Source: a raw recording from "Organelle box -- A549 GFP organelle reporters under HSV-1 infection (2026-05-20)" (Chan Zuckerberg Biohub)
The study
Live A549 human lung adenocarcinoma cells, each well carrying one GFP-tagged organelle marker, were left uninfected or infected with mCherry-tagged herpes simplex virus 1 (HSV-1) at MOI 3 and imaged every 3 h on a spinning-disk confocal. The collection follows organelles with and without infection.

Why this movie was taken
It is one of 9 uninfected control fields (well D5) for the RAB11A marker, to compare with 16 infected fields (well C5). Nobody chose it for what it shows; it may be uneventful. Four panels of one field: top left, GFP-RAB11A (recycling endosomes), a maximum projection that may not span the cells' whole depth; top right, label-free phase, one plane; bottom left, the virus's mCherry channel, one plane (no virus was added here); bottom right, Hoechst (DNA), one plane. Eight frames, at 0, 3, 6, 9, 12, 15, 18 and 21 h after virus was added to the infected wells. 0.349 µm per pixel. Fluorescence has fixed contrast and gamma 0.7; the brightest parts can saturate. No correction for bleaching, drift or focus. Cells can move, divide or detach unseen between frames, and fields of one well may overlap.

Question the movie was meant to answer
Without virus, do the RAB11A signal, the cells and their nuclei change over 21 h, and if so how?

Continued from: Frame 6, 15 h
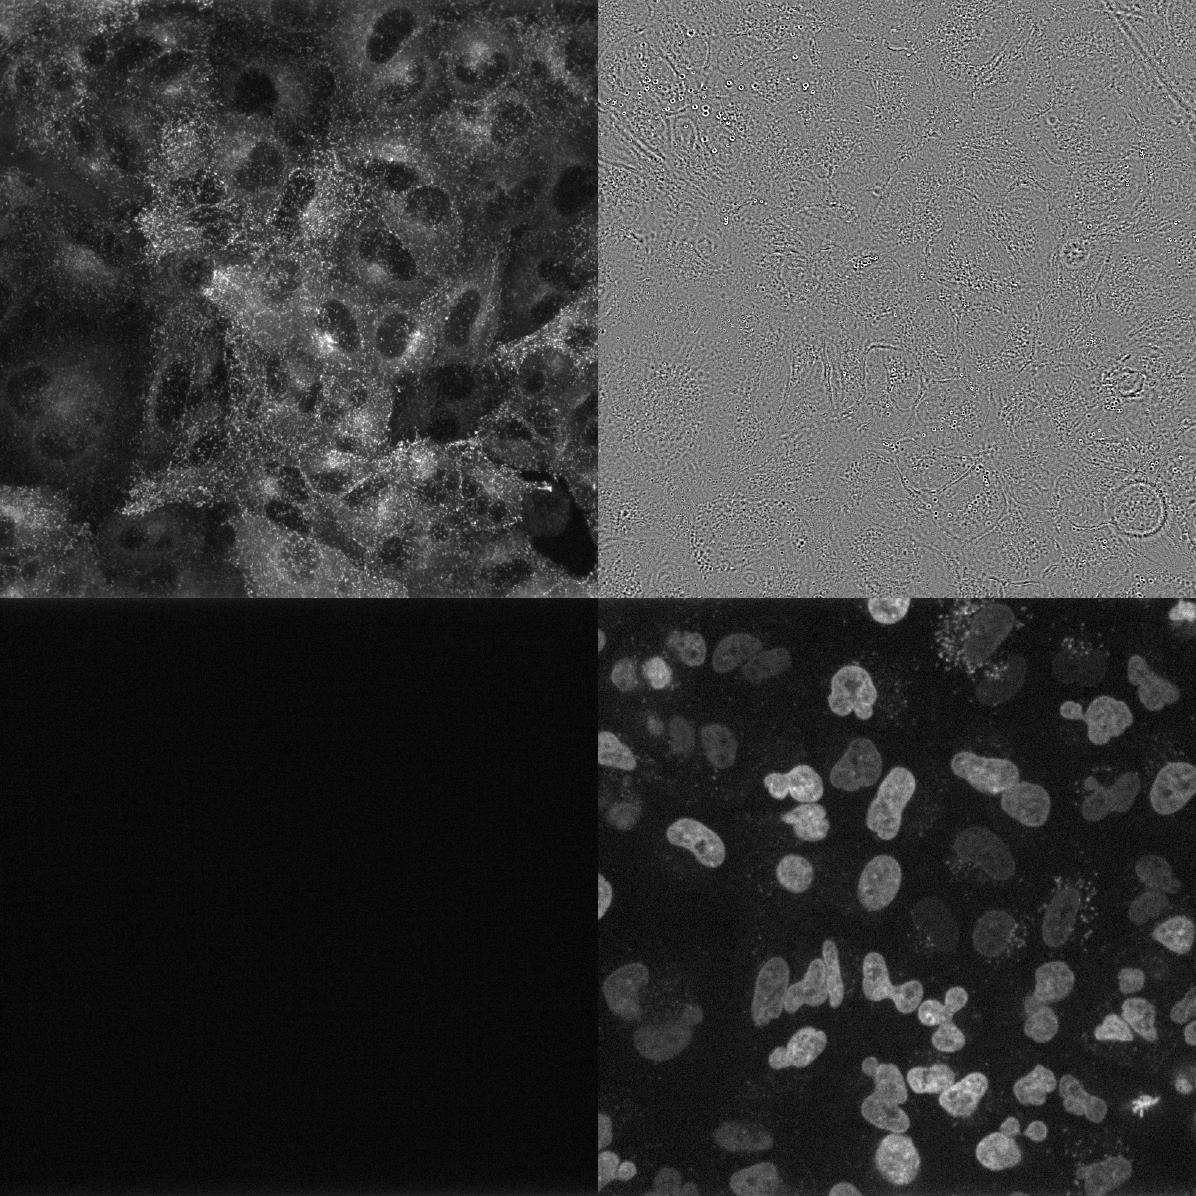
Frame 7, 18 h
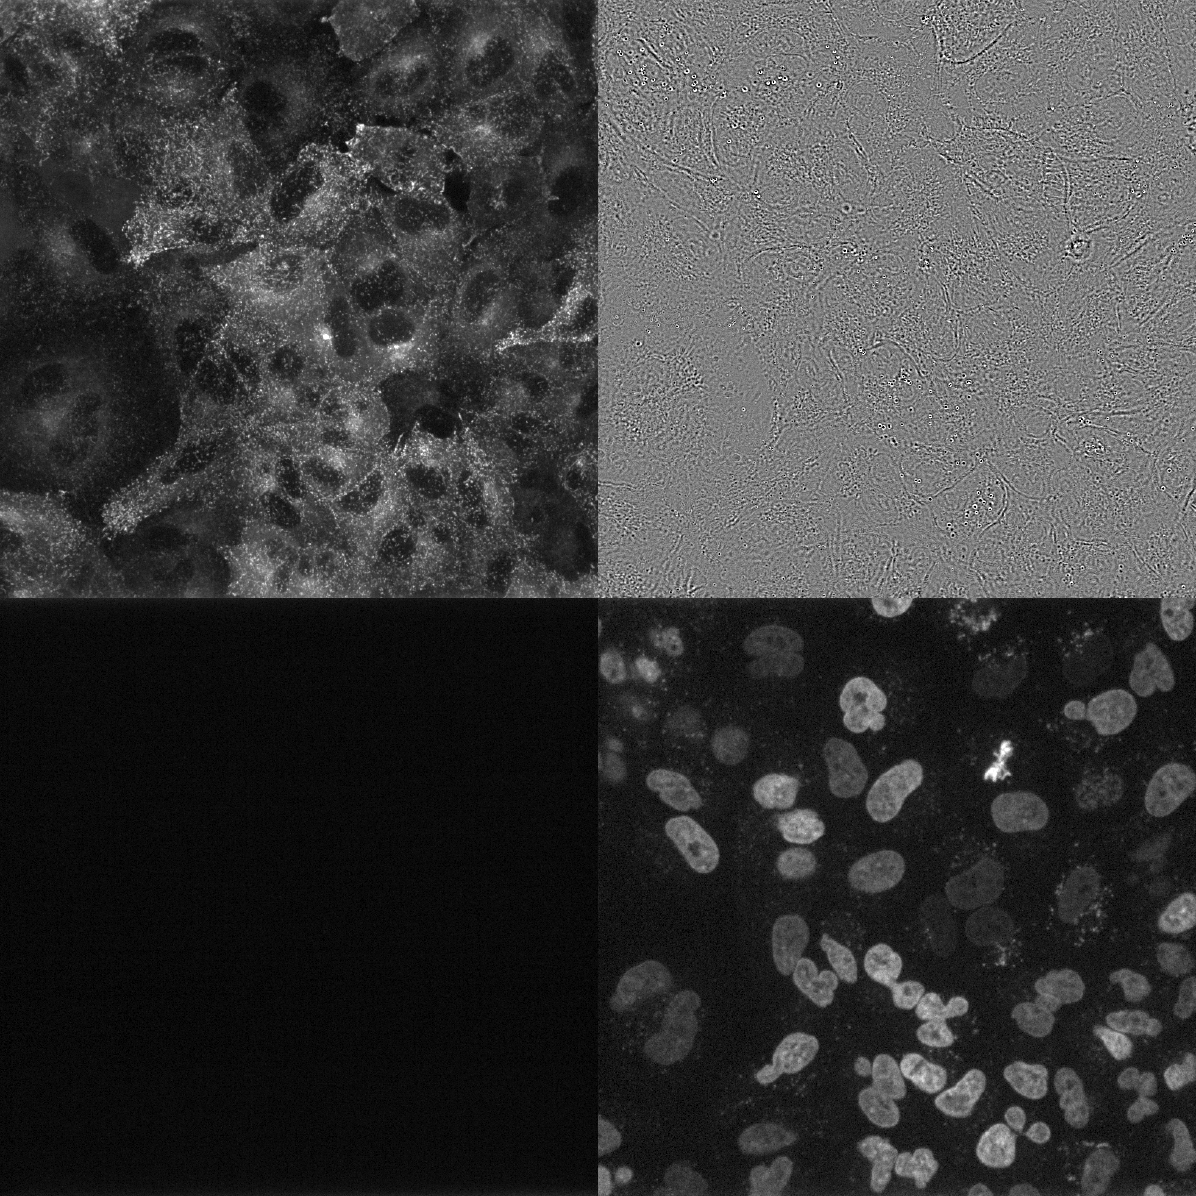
The uninfected cells keep cycling in a nearly closed sheet. The prometaphase cell near the lower margin has lost its rounded outline and condensed chromosomes. A cluster of small, decondensed nuclear lobes now lies nearby, probably a product of that mitosis. If so, some chromosomes may have rebuilt envelopes separately, which would explain this line's lobed nuclei without virus. A large oval nucleus farther along that margin has been replaced by two smaller, lobed ones, suggesting another division between frames.

Higher in the sheet, an elongated nucleus has condensed into a jagged mass about 15 µm long, while its oval neighbour persists. This fits prometaphase or an irregular metaphase plate better than apoptosis. RAB11A puncta fill this cell and concentrate at one edge, beside a new RAB11A-poor crescent, perhaps left by retraction.

The lower-left protrusion has advanced about 9 µm, its tip still rich in puncta, and compact juxtanuclear clusters remain near the dim nuclei. Recycling compartments thus still follow cell state rather than being rearranged sheet-wide.

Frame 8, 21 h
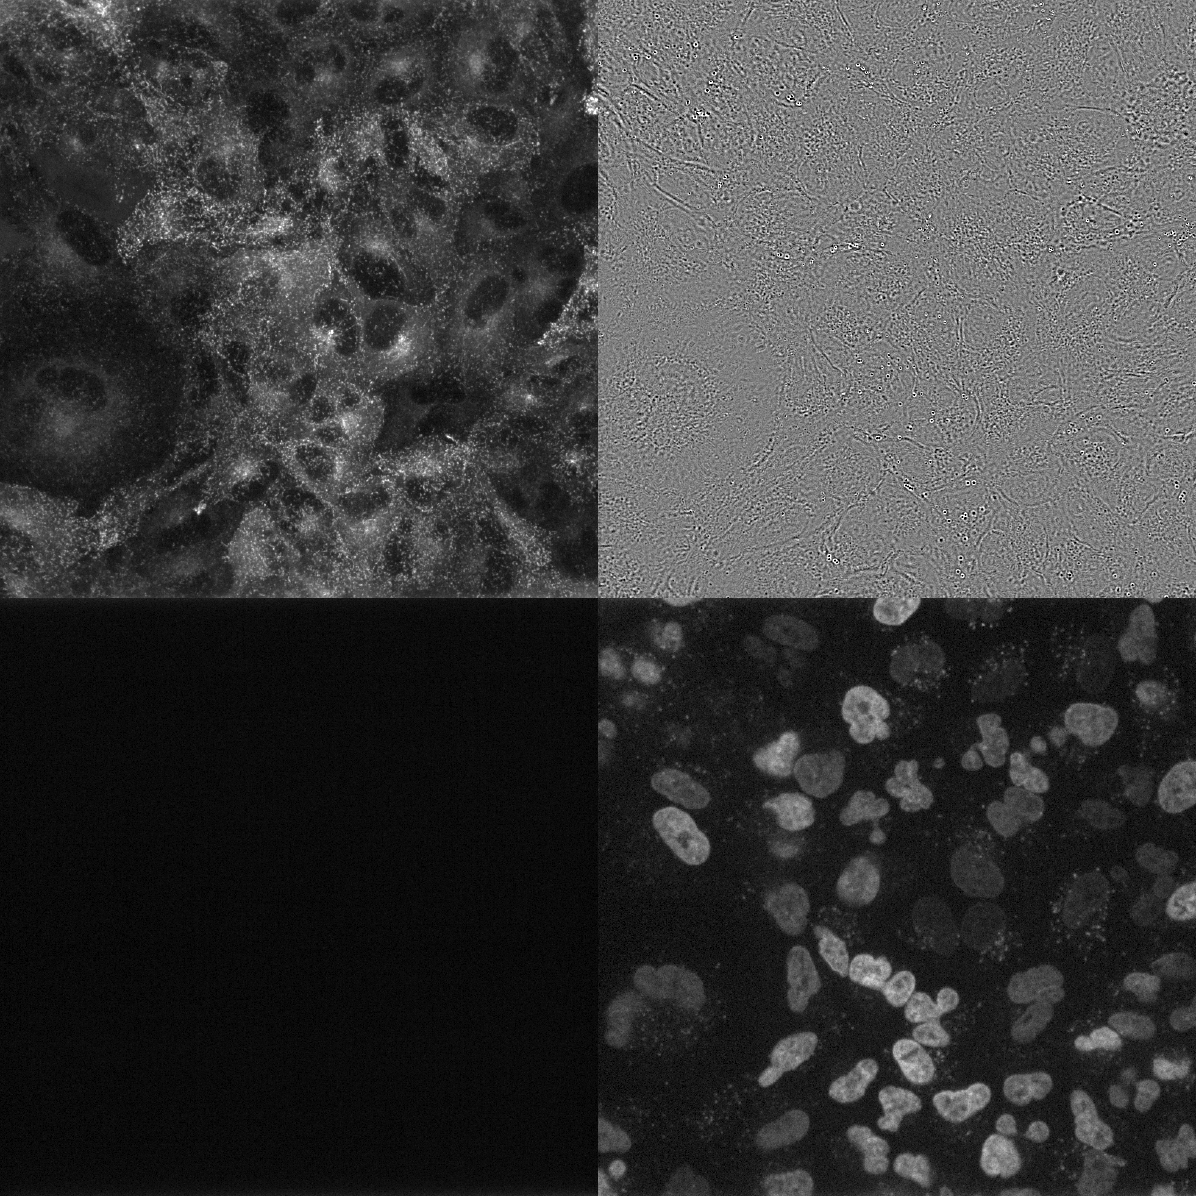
The uninfected cells are still dividing, and the irregular mitotic figure gives a clear example of how lobed nuclei may arise here. The jagged chromosome mass is gone. Two lobed, decondensed nuclei now lie about 17 µm apart around its site, with small DNA bodies nearby, so the cell probably exited mitosis with some chromosomes lagging and rebuilding envelopes separately. A smooth, elongated nucleus close by has also given way to two lobed nuclei and a small body, suggesting another division missed between frames.

The RAB11A-poor crescent beside the first cell has filled and its sharp edge has softened, as expected if the daughters or neighbours respread after mitosis. The lower-left protrusion has narrowed, with RAB11A puncta still along it. The dim, non-dividing nuclei keep their juxtanuclear clusters.

Over 21 h without virus, the cells closed their original gap and divided repeatedly. RAB11A changed with migration and probably division; its bright puncta also became modestly sparser across the sheet, which bleaching, focus or crowding could cause. mCherry stayed empty. Lobed nuclei alone therefore cannot indicate infection.

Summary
RAB11A sits on recycling endosomes that return adhesion proteins and receptors to the cell surface. Here it marks scattered puncta, juxtanuclear clusters that probably surround the microtubule-organizing centre, and a cytosolic haze. From 0 to 6 h, uninfected A549 cells migrated into a gap, led by a cell with puncta crowded at its front. That cell bridged the gap by 6 h; bare area fell from about 8,600 to 4,400 µm² by then and to a few hundred by 12 h, and the upper pocket had closed by 15 h.

Cells also divided throughout: a large cell was rounded with condensed chromosomes at 3 h, separating chromatin masses appeared at 6 h, a probable metaphase plate at 12 h, prometaphase-like chromosomes at 15 h and a jagged mitotic mass at 18 h. Each was later replaced by decondensed nuclei, often lobed. The large cell respread and from 9 h had two nuclei around one RAB11A cluster, so it may have failed cytokinesis or been binucleate before. One RAB11A cluster brightened over a nucleus at 6 h and dispersed by 9 h, when two nuclei lay there. Two dim nuclei kept neighbouring RAB11A clusters throughout.

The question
Partly answered. Without virus, the cells and nuclei change clearly: the 0, 6, 12 and 15 h frames show gap closure, and 3, 6, 12, 15 and 18 h show mitosis. Segmented nuclei rise from about 50 to 78, many small or lobed, though irregular nuclei were already present at 0 h, and Hoechst puncta surround more of them. RAB11A changes locally with protrusion and probably division. Across the sheet its arrangement persists, but bright puncta become modestly sparser (about 1.8 to 1.2% of cell area, scaled to local background). Two other control fields also decline, whereas one infected field rises from about 2.3 to 4.0%. Bleaching, focus, crowding and cell thickness were uncorrected, so the decline cannot be assigned to biology. The mCherry channel stayed empty. Fields of one well are not independent, and 3 h intervals hide most division routes.

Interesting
1. Mitosis often seems to produce lobed nuclei, although two probable daughters look smooth by 12 h. Lagging chromosomes may form separate envelopes, from A549 instability or Hoechst and light damage; a Hoechst derivative causes light-dependent segregation errors in other cells (PMC10509460). Confidence is moderate for the association, low for the cause. Image H2B and lamin every few minutes, with and without Hoechst or with lower exposure.

2. Dim nuclei accompanied by extranuclear Hoechst puncta become more common, and puncta counts also rise in two other control fields. Cells may export dye through ABCG2, which removes Hoechst from other cells (PMC5381900), or trap it in lysosomes or lamellar bodies; focus may also dim nuclei. The pattern is fairly clear, its cause uncertain. Block ABCG2, co-label lysosomes and take z-stacks.

3. RAB11A clusters beside two dim nuclei persist for 21 h, whereas one elsewhere brightens and disperses around a probable division, and the large cell's cluster loosens in mitosis and regathers by 9 h. Recycling endosomes may follow the centrosome cycle; Rab11 endosomes organize at the mother centriole late in division in other cells (PMC8933627). Confidence is high for persistence, low to moderate for the cycle link. Co-image centrosomes and a cell-cycle reporter, then depolymerize microtubules.

